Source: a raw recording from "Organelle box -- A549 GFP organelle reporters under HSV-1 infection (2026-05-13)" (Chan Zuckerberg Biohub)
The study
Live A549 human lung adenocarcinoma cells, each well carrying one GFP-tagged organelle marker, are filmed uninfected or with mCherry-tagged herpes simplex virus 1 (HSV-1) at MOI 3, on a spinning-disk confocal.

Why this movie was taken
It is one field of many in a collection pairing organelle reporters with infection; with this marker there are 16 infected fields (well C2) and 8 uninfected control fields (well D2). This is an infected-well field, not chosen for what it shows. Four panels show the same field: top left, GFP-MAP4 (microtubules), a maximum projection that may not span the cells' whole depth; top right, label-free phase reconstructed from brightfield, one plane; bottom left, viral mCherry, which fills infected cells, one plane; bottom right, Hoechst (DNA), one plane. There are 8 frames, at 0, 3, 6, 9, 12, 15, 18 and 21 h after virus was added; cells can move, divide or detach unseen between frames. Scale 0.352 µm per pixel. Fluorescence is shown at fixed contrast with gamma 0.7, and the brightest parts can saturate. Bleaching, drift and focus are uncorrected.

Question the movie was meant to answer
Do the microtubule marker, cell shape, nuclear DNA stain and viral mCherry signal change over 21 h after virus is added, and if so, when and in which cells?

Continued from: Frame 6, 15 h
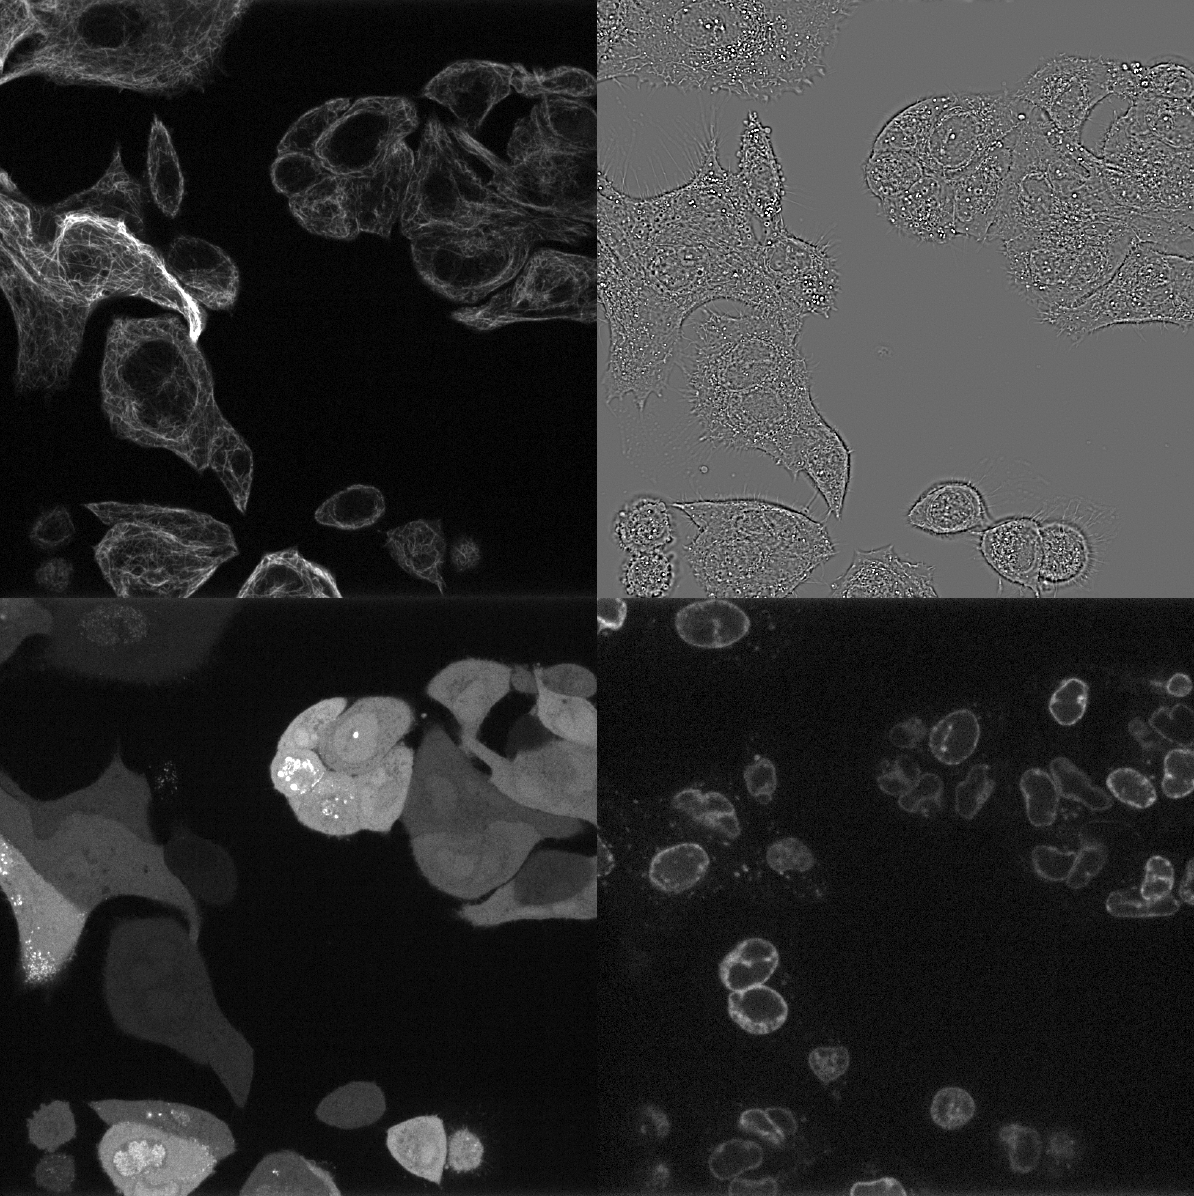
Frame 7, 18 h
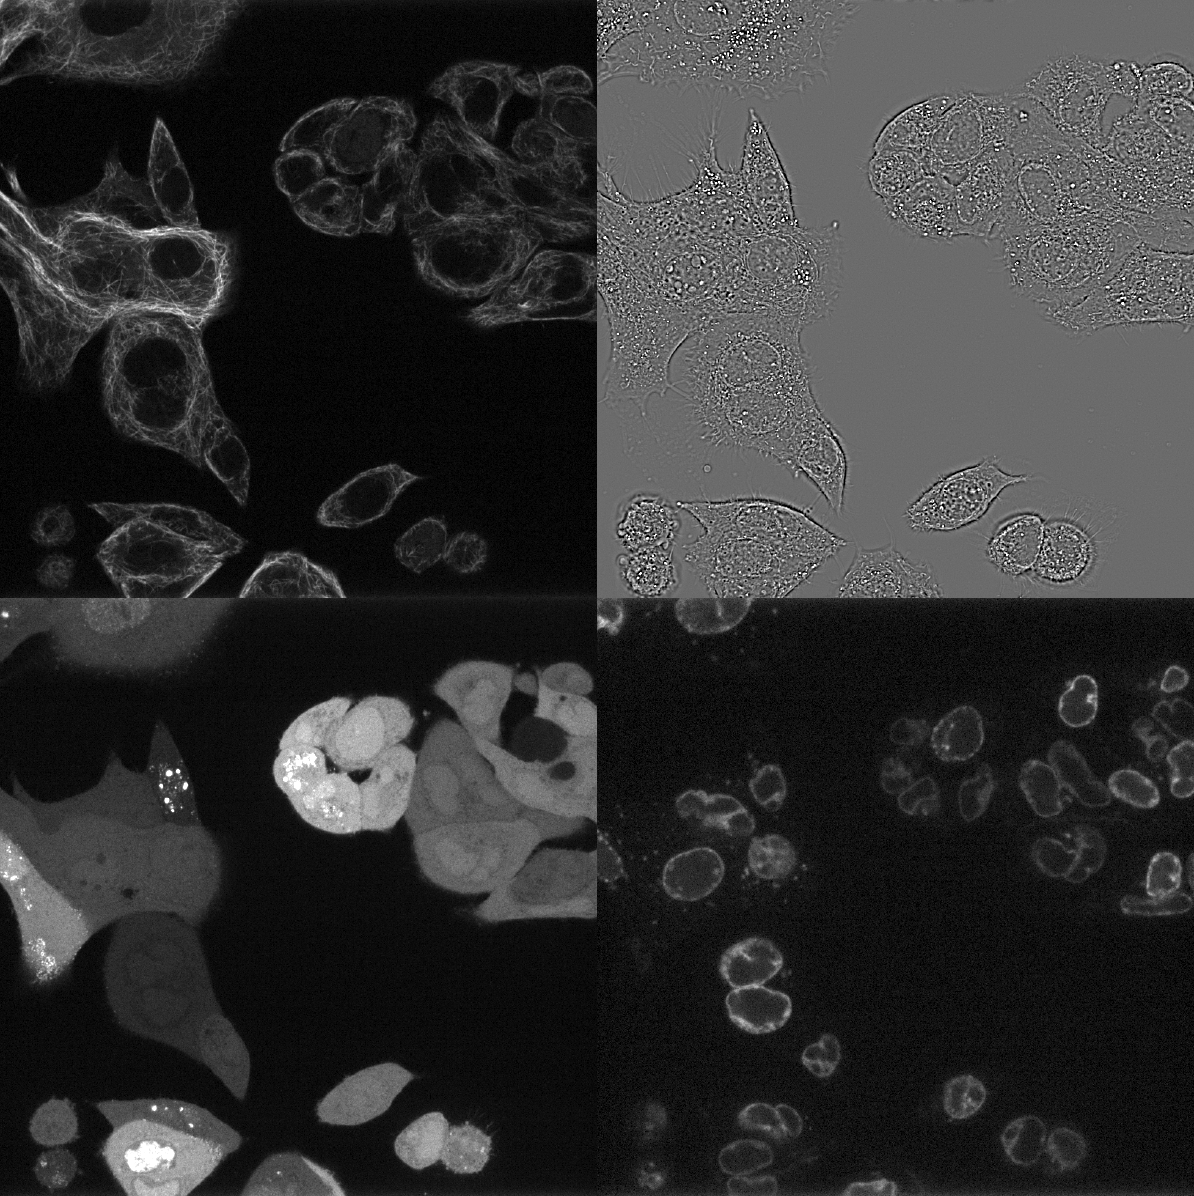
The bright-MAP4 cell has most likely fused with the round probable daughter beside it. Their mCherry boundary has vanished: the larger cell's level is almost unchanged, while the daughter's has jumped to match it, and bright MAP4 filaments now loop around both nuclei. Overlap explains this shared cytoplasm less well. With the earlier right-island pair, this makes two probable fusions, as viral glycoproteins cause in other HSV-1 work. The daughter's nucleus remains largely filled, so much of its new mCherry may be borrowed.

Its spindle-shaped sister now has diffuse mCherry, three hours after its nucleus hollowed, and its fine puncta have given way to larger, much brighter bodies over that nucleus. This fits growing viral assemblies, though aggregates remain possible. The trio's third cell shows the opposite order: its mCherry was already rising before its nucleus became rimmed, as it now has. The visible order of the two signs therefore differs between cells.

Left-island cells have contracted, opening a gap and revealing distinct borders, so the fusion I suggested there now looks unlikely. The trio's smaller ball again shows filament texture, so its earlier haze was probably partly focus.

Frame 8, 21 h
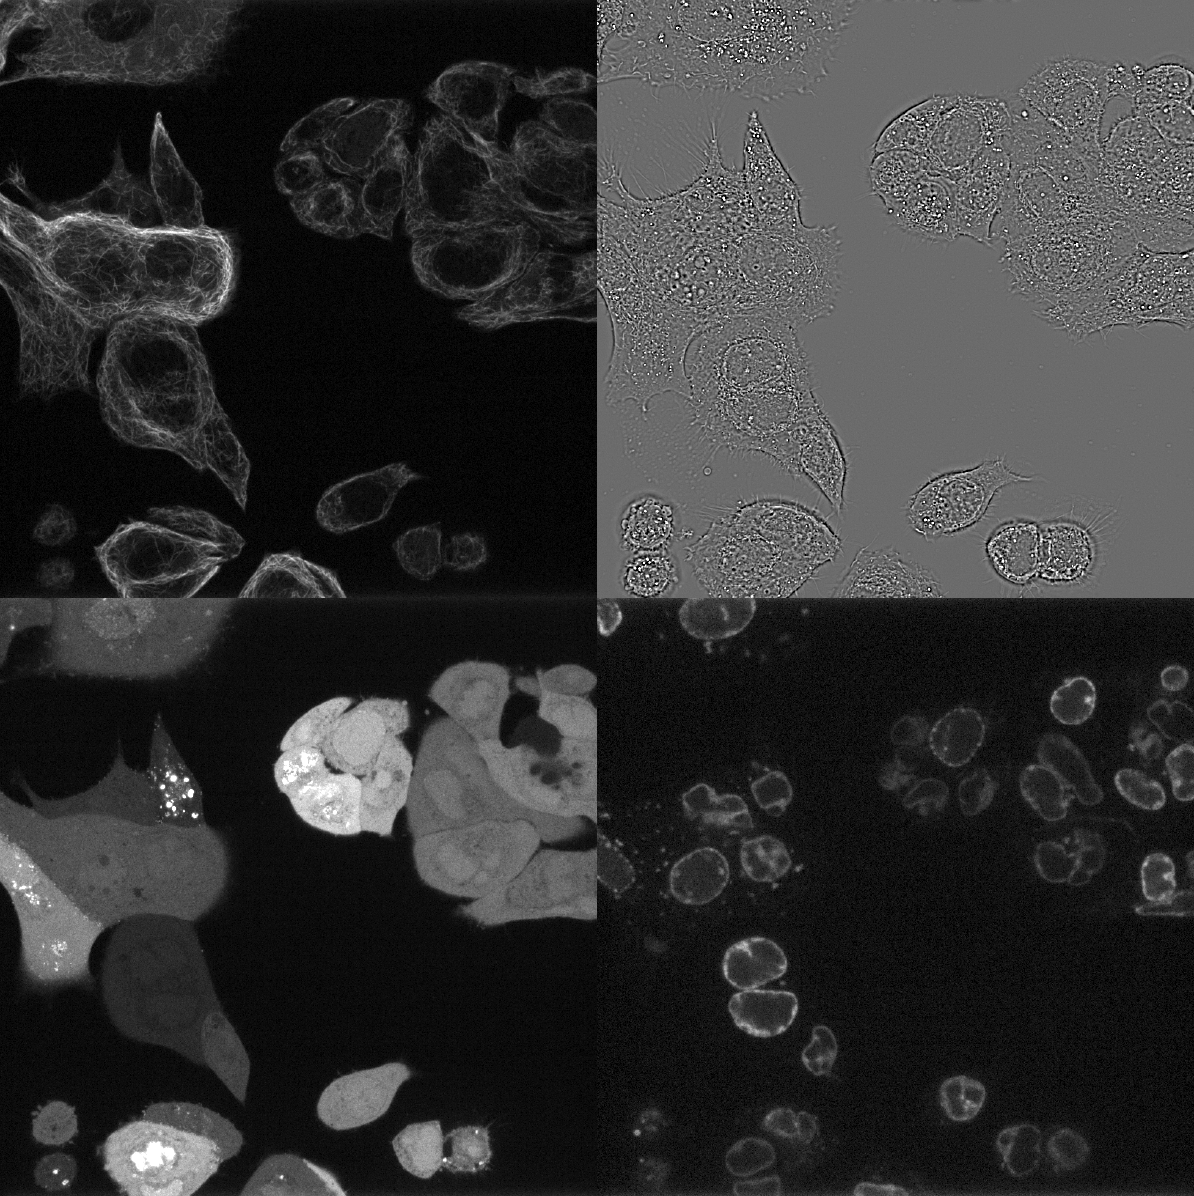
By 21 h the infection is mostly deepening in cells already expressing viral genes, and microtubule loss remains uneven. The fused cell still shares one even mCherry level, supporting fusion. The daughter-derived nucleus, largely filled at 18 h, now has clear cavities separated by Hoechst-bright bands, so viral replication has probably begun there too. Its sister's bright bodies have multiplied and its diffuse mCherry has risen as well, so the reporter is still accumulating rather than simply redistributing.

The early-expressing trio pair shrinks no further, holding at about 600 µm² since 15 h, but its MAP4 keeps dimming and is patchy in coarsely granular cytoplasm, fitting late cytopathic collapse. The flat cell at the top edge, a late starter, has only fine, wavy filaments over a diffuse MAP4 haze. Left-island MAP4 is dim but still filamentous. The two-nucleus cell keeps its network despite enlarged nuclear cavities and weak mCherry, so nuclear remodelling alone does not dismantle microtubules.

The lower granular edge cell keeps its total mCherry, now with a bright spot, so it shows no sign of leaking. Most cells retain mCherry, arguing against widespread lysis. One right-island cell stays very faint, little brighter than at 12 h.

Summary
HSV-1 uses host nuclei to transcribe and copy its DNA, and in other work growing replication compartments push chromatin to the nuclear rim [PMC6832731]. This movie fits that sequence, staggered between cells. At 0 h the cells are in interphase, with dense microtubule networks and textured nuclei. Faint mCherry appears at 3 h, fills about eight cells by 6 h, most by 9 h and nearly all by 12–15 h, brightening after that. Hollow, Hoechst-rimmed nuclei spread as well. In the trio's third cell, a trace of mCherry is present at 9 h but the nucleus is hollowed only at 18–21 h; in the spindle-shaped daughter, the nucleus is hollow at 15 h before diffuse mCherry. The visible order therefore varies.

Cells contract and separate by 6 h, including many without mCherry, and at least one probably divides between 3 and 6 h. Microtubules rearrange but mostly survive, while overall MAP4 brightness falls. The early-expressing trio pair shrinks by 15 h and its MAP4 becomes patchy, probably cytopathic collapse. Two pairs of neighbours have probably fused, by 12 h and by 18 h. Widespread lysis is not seen.

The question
Yes, all four change, and uninfected fields help with the cause. Viral mCherry is absent at 0 h, obvious by 6 h and nearly universal by 12–15 h. Nuclear DNA stain changes from filled nuclei to rims and bands: about half the measured nuclei are hollow at 21 h, against none at 0 h and 0–19% at 21 h in three uninfected fields. Hoechst also dims in uninfected cells, so part of the dimming is not viral. Cell shape changes by 6 h; uninfected cells instead keep spreading and dividing until they cover nearly the whole field, so the contraction is probably due to virus exposure even where mCherry is not yet visible. Mean MAP4 signal over cell area falls by about 40% here and 50–60% in two other infected fields, but by at most about 5% in uninfected ones, so bleaching is not the main cause. Clear filament loss is limited to the trio pair and the late-starting flat cell. In other work, viral ICP0 dismantles microtubules [PMC2882321]; nothing here reports ICP0. Fields from one infected and one uninfected well cannot give rates.

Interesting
1. Two neighbour pairs probably fused. In the right island, a positive and a dark cell (9 h) share one mCherry level and one MAP4 ring at 12 h. The bright-MAP4 cell and a probable daughter do the same at 18–21 h, the daughter's level jumping to match. Fusion is not proven: the two-nucleus cell and its small neighbour nearly matched at 15 h, then differed by 21 h. Photobleaching one side, or a membrane dye, would test continuity.

2. The two-nucleus cell develops large nuclear cavities by 15–21 h while mCherry stays weak and its microtubules persist, and the spindle-shaped daughter's nucleus hollows before diffuse mCherry appears. Reporter brightness may therefore be a poor measure of infection stage, perhaps because some cells dilute the reporter or express it poorly. I am confident of the mismatch, less of its cause. Staining for ICP8, a viral replication protein, and measuring total mCherry per cell would help.

3. Bright mCherry bodies build up in some cells only: in the left island's round cell from 6 h, over the nucleus in the lower-left cell (15–21 h) and in the spindle-shaped daughter (18–21 h). They could be viral assemblies, reporter aggregates or, outside nuclei, lysosomes holding acid-stable mCherry. I cannot choose between these; z-stacks with capsid and lysosome markers could.

